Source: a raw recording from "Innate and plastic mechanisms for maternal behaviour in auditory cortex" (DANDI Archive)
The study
Virgin female mice can learn to retrieve isolated pups while co-housed with a mother and litter. The authors imaged calcium in excitatory or inhibitory neurons of auditory cortex during pure tones, recorded pup calls and calls morphed in tempo, asking how much cortical sensitivity to pup calls is innate and how experience and oxytocin shape it.

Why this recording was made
It is one of many, not chosen for what it shows, and may be uneventful. It is a baseline recording from mouse NV58 (C57BL/6), a pup-naive virgin, before co-housing. Prototypical calls, those with the most common interval between syllables, were played; sound times are not stored, so brightening cannot be tied to a call. One grey panel shows in vivo two-photon imaging of excitatory neurons; a cell brightens as calcium rises with firing. The indicator is not named. The clip has 232 frames over 59.14 s (about 0.26 s apart), from raw frames 834-1067 of 1220. A 3-frame running mean (0.8 s) and slight smoothing blur fast events; contrast is fixed. Motion and bleaching are uncorrected, so whole-field shifts or brightness changes may not be neural. Scale is unknown; the picture may be rotated or mirrored.

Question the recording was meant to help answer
How do excitatory neurons in a pup-naive female's auditory cortex behave while prototypical pup calls are played?

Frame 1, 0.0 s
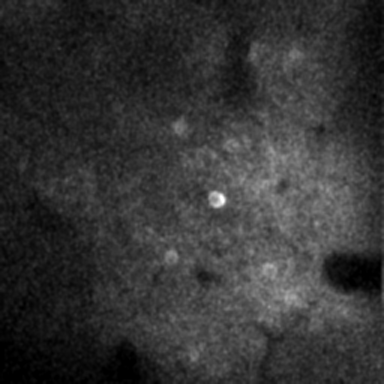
Excitatory neurons of the auditory cortex sit here in a dense mesh of dendrites and axons, the neuropil, which gives the diffuse glow between cell bodies. Thalamic and local cortical inputs drive these cells while inhibitory neurons, presumably unlabelled here, limit when they fire. Each spike lets calcium in through voltage-gated channels; the indicator binds it and brightens, then fades over hundreds of milliseconds or more as calcium is pumped out, so the signal is a slow trace of firing. The dark, sharp-edged gaps are probably blood vessels, which hold no indicator and shadow the tissue beneath.

The recording asks whether a female with no pup experience already has neurons that respond to prototypical calls. In other studies, cortical responses to pup calls strengthen with maternal experience and oxytocin; this is the baseline before co-housing.

At this moment most of the population looks quiet or dim: a few somata stand out faintly from the neuropil. One neuron near the centre is far brighter, with a ring around a dimmer middle, as expected when indicator fills the cytoplasm but stays out of the nucleus. It may be firing, or it may simply hold more indicator or a high resting calcium; only its change over time can tell.

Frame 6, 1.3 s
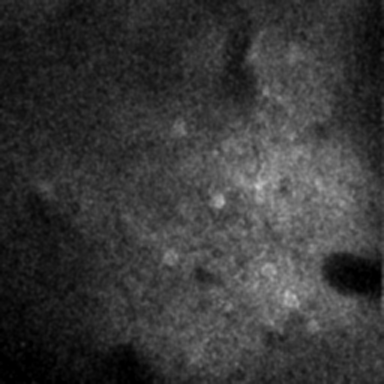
The bright central neuron is losing its calcium signal, most likely as the end of a burst of firing that began before the clip. It fades step by step over about a second, fastest in the first half second, and now stands only modestly above the neuropil. That is roughly the pace expected when spiking stops and pumps and exchangers clear calcium while the indicator lets it go. This favours firing over a merely high indicator content, the alternative left open earlier.

The plane of focus has probably also shifted slightly: the neuron's ring shape is less distinct, faint cells at the edges of the field fade, and small spots appear elsewhere. That could account for part of the dimming, but two neighbouring ringed somata keep nearly the same brightness, so it probably does not explain all of it.

No other cell body clearly switches on, but the neuropil does begin to change. Its diffuse signal has started to rise across the field by 1.3 s, most strongly in a patch near the centre, which probably means that many axons and dendrites are becoming active. One soma near the large vessel looks crisper, but focus could do that.

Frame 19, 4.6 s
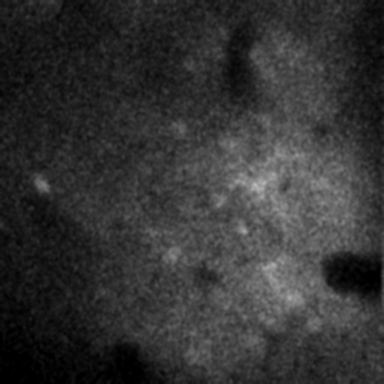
The neuropil across the whole field raises its calcium in one slow wave, while single elements of the excitatory network light up at different moments. The diffuse glow peaks at about 2.0-2.3 s, roughly a fifth above its starting level, and has subsided by about 4 s. The lumen of the large vessel stays equally dark and the ringed somata do not gain, so stray light or brighter illumination is an unlikely cause; many axons and dendrites were probably active together, with small processes showing briefly near the lower edge. In visual cortex the neuropil signal pools many such processes and is coherent over at least 200 μm [PMC5519560]. Sound-driven input or a change in arousal could each do this, and the movie cannot tell them apart.

An elongated cell or process at the field's far edge, beside a dark vessel-like band, brightens over about a second and stays bright to the end. The central neuropil patch rises with the wave but outlasts it, holding its level until about 3.3 s and then fading only partly. The round central soma near it continues its decline.

A compact spot among the central cells peaks at about 3.5 s and falls by half within about a second, suggesting a brief burst. It looks smaller than the ringed somata, so it may be a dendrite or the edge of a cell body. The general dimming after 2.5 s is the wave subsiding.

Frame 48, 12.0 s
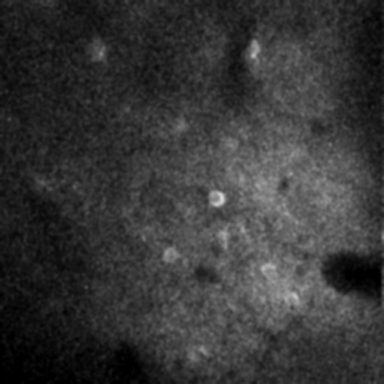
The network's firing stays sparse, but different cells and processes take turns. At about 7 s the compact spot among the central cells lights up again, more strongly than before, and stays raised for over three seconds with a second small peak near 9.2 s, fading by about 11 s. This repeat suggests recurrent activity, probably in a dendrite cut across by the imaging plane or the edge of a soma. At the same time a thin, curved process with a bright end appears above it, then almost vanishes within about a second; another appears near the lower edge at about 8 s. These are probably dendrites or axons with brief calcium rises, though a short focus shift could bring a process into view.

Later, activity shows in cell bodies. A cell beside the elongated vessel brightens by about 10 s, and between 11 and 12 s a soma in the dim outer region and the ringed central neuron join it. The central neuron, probably the one fading at the start, had remained as a faint ring, so its return supports renewed firing. A second compact element, little more than a cell's width from the first, also begins to rise as the first goes dim. Steady ringed neighbours argue against focus alone. The far-edge element has largely dimmed.

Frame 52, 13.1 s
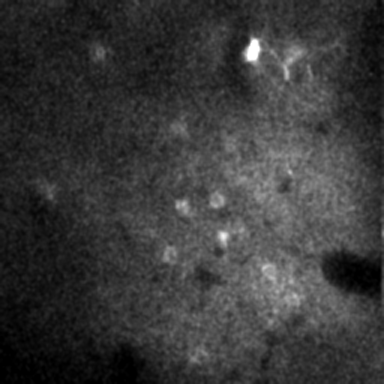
The neuron beside the elongated vessel goes into a strong burst: its calcium climbs from modest to the top of the display range within about half a second and stays there, so spikes are probably still arriving faster than pumps can clear the calcium. From about 12.5 s a forked process next to it emerges, with a thin strand running toward the soma and a separate fine process beyond. These are probably the cell's own dendrites, filled with calcium by spikes travelling back from the soma. Such spikes take only milliseconds, so the delay more likely reflects calcium building up, or a small focus shift bringing the branches into view; they could also belong to another neuron.

Among the central cells, the ringed neuron fades as a soma close by switches on. The second compact element, which began to rise before 12 s, peaks at about 12.8 s with a short tail below it, as a small soma edge or dendrite might look, while the compact spot seen earlier stays low. These opposite changes argue against focus alone and fit staggered firing. The far soma dims again.

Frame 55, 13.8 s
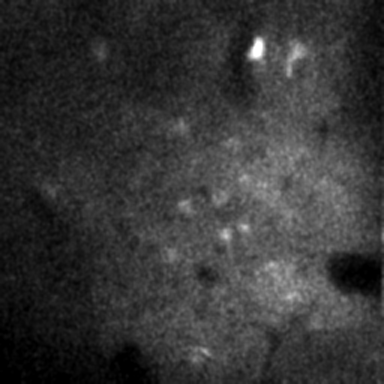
The neuron beside the elongated vessel still holds very high calcium, so its burst has either continued or ended too recently for much clearance. Its signal stays at the display ceiling, which hides small changes, although the saturated area narrows by about a third.

Most other changes probably come from tissue movement rather than firing. Over about half a second the ringed somata blur and dim together, the vessel outlines shift, and a curved process near the lower edge sharpens. The thin strand toward the bursting cell and the finer processes beyond it vanish while the thicker limb remains. Calcium could clear faster from thin branches, but losing them alongside the rings favours a change of focal depth. This weakens my earlier reading of calcium building up in that cell's dendrites.

The second compact central element loses part of its signal, and a faint tail shows below it, which supports its being part of a dendrite or a soma giving rise to one. The first compact spot, quiet since about 11 s, brightens slightly beside it. These opposite changes make separate activity likelier than refocusing alone.

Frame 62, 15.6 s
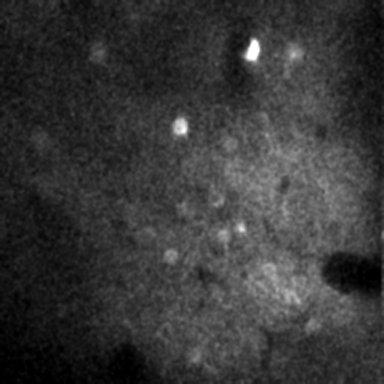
A second neuron now joins the bursting cell beside the elongated vessel. A soma between that cell and the field's dim outer region, only faintly visible before, brightens severalfold between 14.3 and 14.8 s and stays high to 15.6 s. Short stubs at its edge, probably the bases of dendrites, show at first. By the end its middle looks slightly dimmer than its rim, as expected for indicator kept out of the nucleus. The tissue shifts at the same time: several faint rings and small vessels sharpen while the curved process near the lower edge blurs. That refocusing may add to the rise, but no other soma gains nearly as much, so a burst of spikes is the likelier main cause.

The vessel-side neuron remains at the display ceiling about three seconds after its jump, and its saturated area widens again, which favours continued firing over slow clearance alone. The forked process beside it loses its limb, leaving a rounder spot, probably through focus. Of the paired central elements, the one that peaked near 12.8 s keeps dimming while the original compact spot climbs, so they probably belong to separately active elements.

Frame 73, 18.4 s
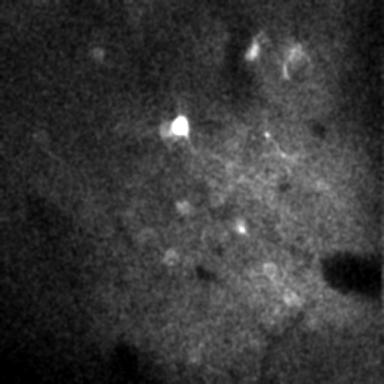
The second neuron fires again while the first, beside the elongated vessel, runs down. The second neuron's calcium sags until about 17 s, then climbs to the display ceiling by 18.4 s, fastest in the last second, so a new burst probably arrived before the earlier calcium had cleared. A dimmer body beside it begins to rise almost as the climb starts and is clear by 17.9 s, perhaps a neighbouring soma, and a thin strand, probably the second neuron's dendrite, leaves its base at the end. The vessel-side neuron loses its saturated area gradually over about two seconds, as expected when firing slows or stops and calcium is cleared.

Other elements fire again too. The compact central spot peaks near 16.5 s, dips by 17.7 s and is rising once more at 18.4 s, and the soma close to the ringed central neuron, which first switched on near 13 s, has a second event at about 18 s, this time without the ringed neuron.

A curved process with a bright end, probably the one seen at 7 s, appears by 16.1 s and persists, so it is either active for longer this time or held in focus. At 18.4 s the forked process regains its limb and other fine strands emerge, which suggests another focus shift. Its return as the vessel-side soma dims weakens my guess that it belongs to that cell.

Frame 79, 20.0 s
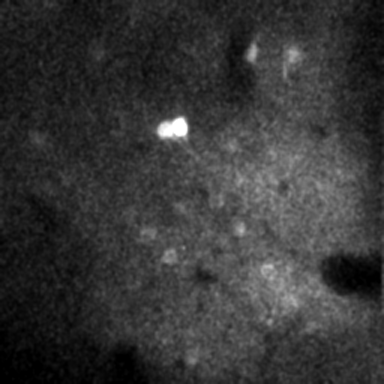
A third excitatory neuron now fires strongly, pressed against the second one. The dim body noted at 18.4 s climbs to near the display ceiling, mostly between 18.7 and 19.5 s, and shows a slightly dimmer middle, which supports its being a separate soma. Because the second neuron was already at the ceiling and barely widens, stray light from it is an unlikely cause. The main climb follows the second neuron's by a little over a second, although a first, weak rise began almost with it, so the pair may share input or one may help excite the other, but one sequence cannot show either. The second neuron stays at the ceiling, its probable dendrite still visible, so it is likely still firing.

The vessel-side neuron keeps running down, and the compact central spot loses nearly half its signal after about 19 s. The soma near the ringed central neuron also clears the calcium of its event at 18 s. A faint ringed soma among the central cells emerges by 19.2 s, then weakens. The curved process disappears by about 19.2 s as another faint ring appears nearby, which favours a focus shift. Some of these smaller changes may therefore not be firing.

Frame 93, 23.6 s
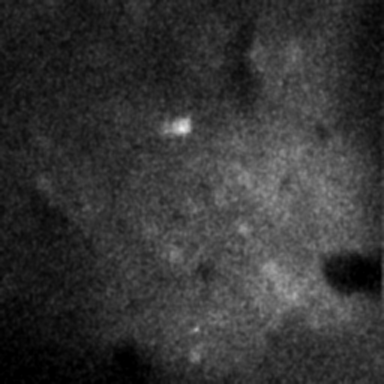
The third neuron's burst ends first, although it started later than its neighbour's. Its calcium drops from near the ceiling within about a second, then falls more slowly, as expected when spiking stops and pumps clear the cell. The second neuron stays saturated until about 23.0 s, the saturated area shrinking gradually, so it probably kept firing longer or began from a higher peak hidden by the ceiling. These different courses show that the pair is not locked together, whatever input they may share.

The compact central spot brightens again, from a low at 20.5 s to a peak at 21.8 s, then fades, another brief event in a recurrently active element. The vessel-side neuron and the process beside it run down towards background.

The final drop is not all clearance: by 23.6 s the bright pair, the ringed somata and the vessel-side cell dim or blur together while a tiny spot appears near the lower edge, which points to a focus shift. No new soma clearly fires.

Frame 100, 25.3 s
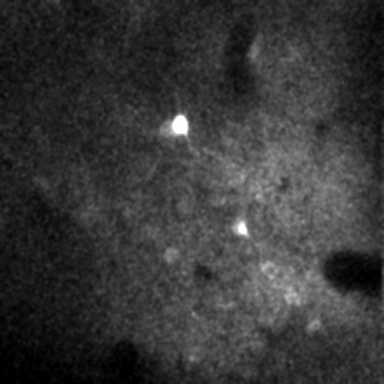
The second neuron fires a new burst, and this time the compact central element rises with it. Both change little until 24.6 s, then climb steeply from about 24.8 s. The second neuron reaches the display ceiling by 25.1 s, and the central element becomes brighter than at its last peak. The near-simultaneous onset could reflect shared input, perhaps sound-driven, or chance; frame averaging hides their exact order. The third neuron, pressed against the second, gains only slightly by 25.3 s, partly perhaps from its neighbour's glow, and stays far below its earlier peak. It also stayed dark through the second neuron's first burst at 14.5 s, so its strong rise at 19 s was not a fixed coupling.

The ringed somata and small vessels regain their outlines from 24.6 s, so focus has returned, but they gain far less brightness than these two elements, which favours firing. By 25.3 s a thin process extends from the second neuron's base and a fainter one from its opposite side, probably its dendrites. The central element now has a tapered body leading into a faint strand, which fits a soma edge giving rise to a dendrite better than an isolated dendritic cross-section. The vessel-side neuron remains near background.

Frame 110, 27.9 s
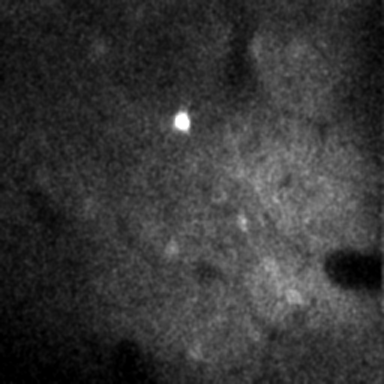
The two elements that rose together now part ways. The compact central element brightens slightly further until about 26 s, then loses most of its calcium over the next two seconds and ends only modestly above the neuropil, as expected when a short burst stops and the cell clears its calcium. The second neuron stays at the display ceiling throughout, but its saturated area shrinks by about a third from 25.3 s, so its firing has probably slowed from a peak well above the ceiling. Their shared onset therefore did not lead to a shared time course; a common input, if there was one, did not set how long each stayed active.

The third neuron's slight rise ends near 26 s and fades while the second is still saturated. Focus also drifts: from about 26.6 s the second neuron's lower dendrite and the ringed somata blur, and a faint soma-like patch appears in the dim outer region by 27.1 s. The third neuron's fading could be partly focus, but the steep loss in the central element exceeds that of its ringed neighbours, favouring real clearance. No other neuron clearly starts a burst.

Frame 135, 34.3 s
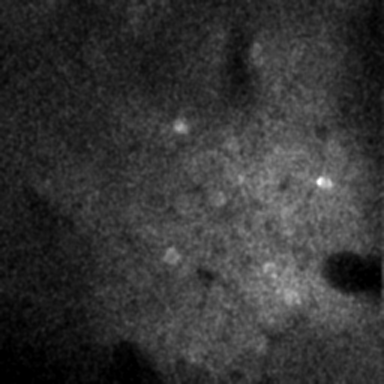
The second neuron's long burst winds down as other elements fire around the central cells. The second neuron leaves the display ceiling between about 30 and 31 s and keeps dimming, ending modestly above the neuropil with no fresh rise. This decline is much slower than the third neuron's initial fall near 20-21 s, so its firing probably tapered off, or much stored calcium was hidden above the ceiling; a single abrupt stop from a modest level fits less well.

The compact central element runs down to near background, but the second compact element beside it, last bright near 12.8 s, fires again: it rises from about 29.2 s, peaks at 30.5-30.7 s and is mostly gone by 32 s. The first stays dark throughout, which supports their being separately active. At 30.0 s a long, thin, beaded arc crosses the neuropil and is gone by 31.2 s: probably a dendrite or axon, either briefly active or carried into focus, since nearby rings sharpen then too.

Between 33.3 and 34.3 s a paired spot appears where nothing stood out just before, touching the ceiling. One ringed soma near the large vessel weakens at the time, so the focus is not perfectly still, but two others keep their brightness and none gains, favouring firing over refocusing. Its two lobes may be parts of one soma or adjacent processes.

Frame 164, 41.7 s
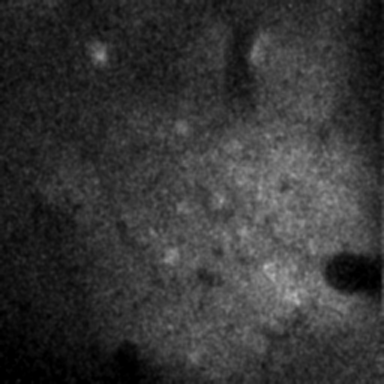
The network returns to sparse, low activity, and its strongest signals run down. The paired spot loses most of its calcium by 35.6 s and is gone by about 36.5 s. Such a quick loss fits a brief event in thin processes, which clear calcium fast because they have much membrane for their volume. Slight refocusing may contribute, as nearby rings sharpen at the same time. The second neuron keeps fading with no new burst and is back at the faint level it had before its first burst by about 37.5 s, where it stays.

The ringed central neuron brightens modestly from about 36.9 s and subsides within about two seconds. Its ringed neighbours gain less, so a few spikes are likely, though sharper focus may add to the rise. The compact central element shows a small event at about 41 s, its first since 26 s.

In the dim outer region, a soma emerges by 38.7 s, then brightens clearly by 41.7 s as central rings blur. It is probably firing, but a depth change could help reveal it. A curved strip along the elongated vessel's wall also brightens by 40.5 s; it may be part of the vessel-side neuron or another process.

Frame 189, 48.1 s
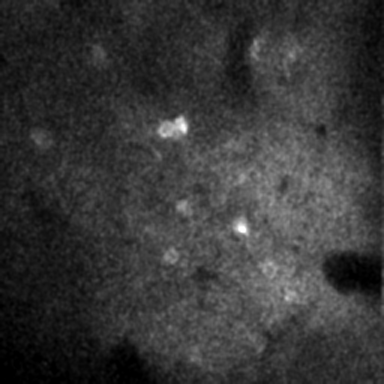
The network becomes active again as several excitatory neurons fire in sequence. The small soma close to the ringed central neuron, which fired near 13 and 18 s, gains calcium from about 42.8 s, reaches the display ceiling by 43.5 s and loses about half its signal by 45.1 s, then lingers at a lower level, suggesting a short, strong burst. The ringed central neuron itself stays dim. The compact central element also rises by 43.8 s, sags until about 46.5 s and rises again to a second peak near 47.3 s, so it fires at least twice. The second compact element beside it brightens only briefly, supporting the earlier reading that the two are separately active.

The second neuron jumps to the ceiling between 46.1 and 47.1 s, about half a second before the compact element's second rise. From about 47.6 s the third, pressed against it, rises and by 48.1 s shows a ring. The main climbs of the pair are again a little over a second apart, as at 18–19 s, which favours shared input or coupling, though the third barely rose at 25 s and not at all at 14.5 s, so any link is unreliable.

The outer soma runs down after 43.8 s. Another faint soma and outlines near the elongated vessel emerge late, perhaps through refocusing.

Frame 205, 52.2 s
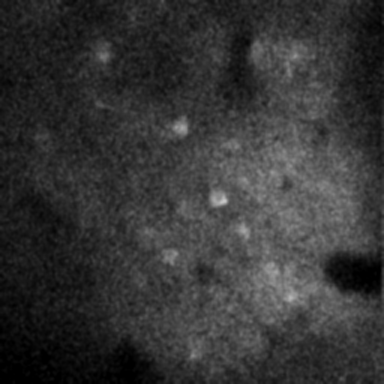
Activity passes to the ringed central neuron as the earlier bursts end. This is the cell that was fading at the start and fired again near 12 s. Its soma is only a faint ring at 48.9 s, becomes a distinct bright ring by 49.4 s and reaches the display ceiling by 50.2 s, when a thin strand, probably a dendrite, leaves it. The dim middle fits indicator kept out of the nucleus, and nearby ringed somata do not gain similarly, so a burst of spikes is the likely cause; it is this cell's strongest event so far. Its calcium then falls over about two seconds, slower than its rise, as expected once firing stops or slows.

The third neuron again runs down before the second, as it did after 20 s, so calcium again outlasts in the same member of the pair. The compact central element fades from 48.1 s, with a small, uncertain recovery near 51.5 s.

By 52.2 s the central rings blur while a strand and a soma in the dim outer region emerge, so a focus shift probably exaggerates the last dimming.

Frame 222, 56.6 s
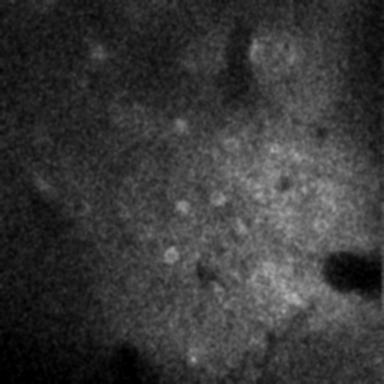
Firing passes to the next cell over: as the ringed central neuron clears its calcium, the soma close to it, which burst at 43 s, starts another, weaker event. The ringed neuron falls until about 54.3 s, then stays a faint ring, probably near its resting level. The neighbour, barely visible at 52.2 s, emerges by 53.8 s, peaks around 55.0–55.3 s and loses most of its rise by 56.6 s. A ringed soma nearby shows no matching rise and fall, so spiking explains this better than refocusing. The two cells also fired in this order near 12–13 s, but with a much shorter gap, and the neighbour fired without the ringed neuron at 18 and 43 s, so a fixed relay between them is unlikely.

The compact central element, just below this pair, is bright at 54.3 and 55.8 s but dimmer between them, perhaps two brief events, though focus jitter could do the same. The strip along the elongated vessel's wall sharpens around 53.8–54.3 s, then softens, and the elongated element at the far edge re-emerges; depth changes may explain both. Overall, activity is settling back to sparse, low levels.

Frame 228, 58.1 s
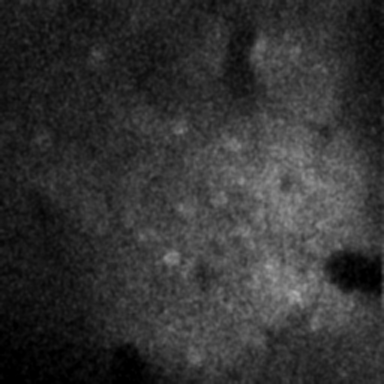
The excitatory population stays at low activity, with no burst approaching the earlier ones. Much of the change probably comes from the tissue moving through the focal plane. A soma near the large dark vessel shows a clear ring at 56.8 s, shrinks to a small spot on one side by 57.3 s and is almost lost by 57.9 s. Calcium clearance should dim a whole ring together, whereas a cell drifting out of the plane would be cut first through its middle and then near its edge.

Among the central cells, another ringed soma emerges by 57.1 s, is clearest around 57.3 s and nearly disappears by 58.1 s. A few spikes could do this, but refocusing is at least as likely, since two other central somata blur and dim meanwhile. The brightest ringed soma remains visible throughout, probably near its resting calcium. By the end, many outlines soften together, so this late dimming is weak evidence for further neural silencing.

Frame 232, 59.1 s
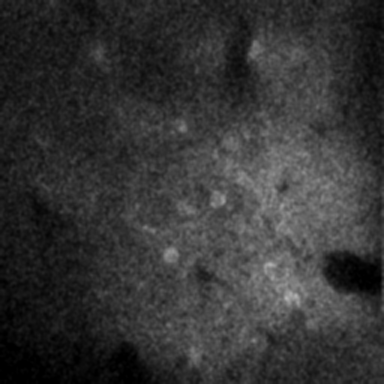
The excitatory neurons end the clip quiet, and what changes is mainly which of them lie in the plane of focus. Near the large vessel, a ringed soma that was still visible at 57.6 s fades by 58.4 s and regains its rim by 58.9 s, and its neighbour sharpens too. This fade and quick return fit movement better than calcium clearance followed by new firing. The other soma near that vessel, lost at 57.9 s, does not come back, so its loss cannot be tested in the same way. A small dark spot, probably a vessel, also becomes crisper; because it should hold no indicator, firing cannot explain that. A thin process among the central cells emerges at the same time.

One central soma brightens modestly by 59.1 s as its ring appears. A few spikes are possible, but refocusing is enough to explain it.

Over the whole minute, this pup-naive female's cortex showed sparse, staggered bursts, with a few neurons firing repeatedly and most showing no clear event. Without sound times, none of this can be called a response to pup calls, nor can the quiet cells be called insensitive to them.

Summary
Excitatory neurons of auditory cortex integrate thalamic and local cortical input, while inhibitory neurons, presumably unlabelled here, restrain them. Spikes admit calcium, which the indicator reports; slow clearance makes each burst outlast its spikes. Over this minute, cell firing was sparse and staggered. The neuropil rose across the whole field at 1–3.5 s, by about a fifth, probably from many axons and dendrites active together. A central ringed soma lost calcium at 0–1.3 s, fired again near 12 s, weakly near 37 s and strongly at 50 s. A soma close to it fired near 13, 18, 43 and 55 s. A compact central element, perhaps a soma edge with its dendrite, rose repeatedly, notably at 3.5, 7, 16.5, 18.5, 22, 25–26, 44 and 47 s; a second one beside it peaked separately near 13, 30.5 and 44 s. The vessel-side neuron burst from about 12.5 s, stayed at the display ceiling until nearly 18 s, then ran down. A second neuron rose at 14.5 s and again near 18 s; a third, touching it, followed, climbing mainly at 18.7–19.5 s. The second fired again at 24.8 s and was back at its starting level by about 37.5 s. A brief paired spot appeared at 34 s. The pair fired again at 46–48 s, before quiet returned after 56 s. Focus shifts throughout make many faint changes uncertain.

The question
Partly. While prototypical calls were played, a few excitatory neurons in this pup-naive female burst strongly, some repeatedly, and most visible cells showed no clear event. The frames at 13.8, 23.6 and 48.1 s show different active sets; 0.0 s shows one bright neuron, and 59.1 s shows a quiet field. Two other baseline recordings of this mouse show the same field. The ringed neuron, the vessel-side neuron and the compact element also fired strongly during pure tones and during mixed calls, and the second neuron did so during tones, so strong bursts here are not by themselves a sign of call preference. Spontaneous, movement-related and sound-driven firing would all look alike. Without sound times, the movie cannot show whether any neuron responded to a call, how reliably, or whether sensitivity is innate. It also contains no other stimulus and no later session, so it cannot test tempo preference, experience or oxytocin.

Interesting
1. The third neuron's main rise trailed the second's by about 1.3 s both at 18–19 s and at 46–48 s, but it was silent at 14.5 s and barely rose at 25 s. In the same mouse's pure-tone recording the second neuron had two strong bursts with the third silent. This could mean shared input on some occasions, weak coupling or chance. Confidence is low; longer, faster imaging with shuffled-time controls, then paired recordings, would test it.

2. The second neuron stayed at the ceiling for more than five seconds after 25.1 s and faded slowly, whereas the third lost about half its signal within 1.5 s of its peak near 20 s. It may sustain firing, or clear calcium or release it from the indicator more slowly. I am confident the courses differ, but not why; targeted electrical recording during imaging, with an unsaturated display, would separate these.

3. Some bursts coincided with focus shifts, as at 14.3–14.8 and 24.8 s. The animal's movement or arousal may have changed both tissue position and firing, although refocusing may exaggerate the rises. Confidence is low; a calcium-independent second fluorophore plus running and pupil tracking would test this.

4. The field-wide neuropil rise near 2 s was the largest of the clip, yet few cell bodies fired with it. It may mark shared input, from a sound or from arousal, that most cells filtered out; neuropil is far more coherent than cell firing in visual cortex [PMC5519560]. I am fairly confident of the rise, but not of its cause; sound times with pupil tracking would separate the two.

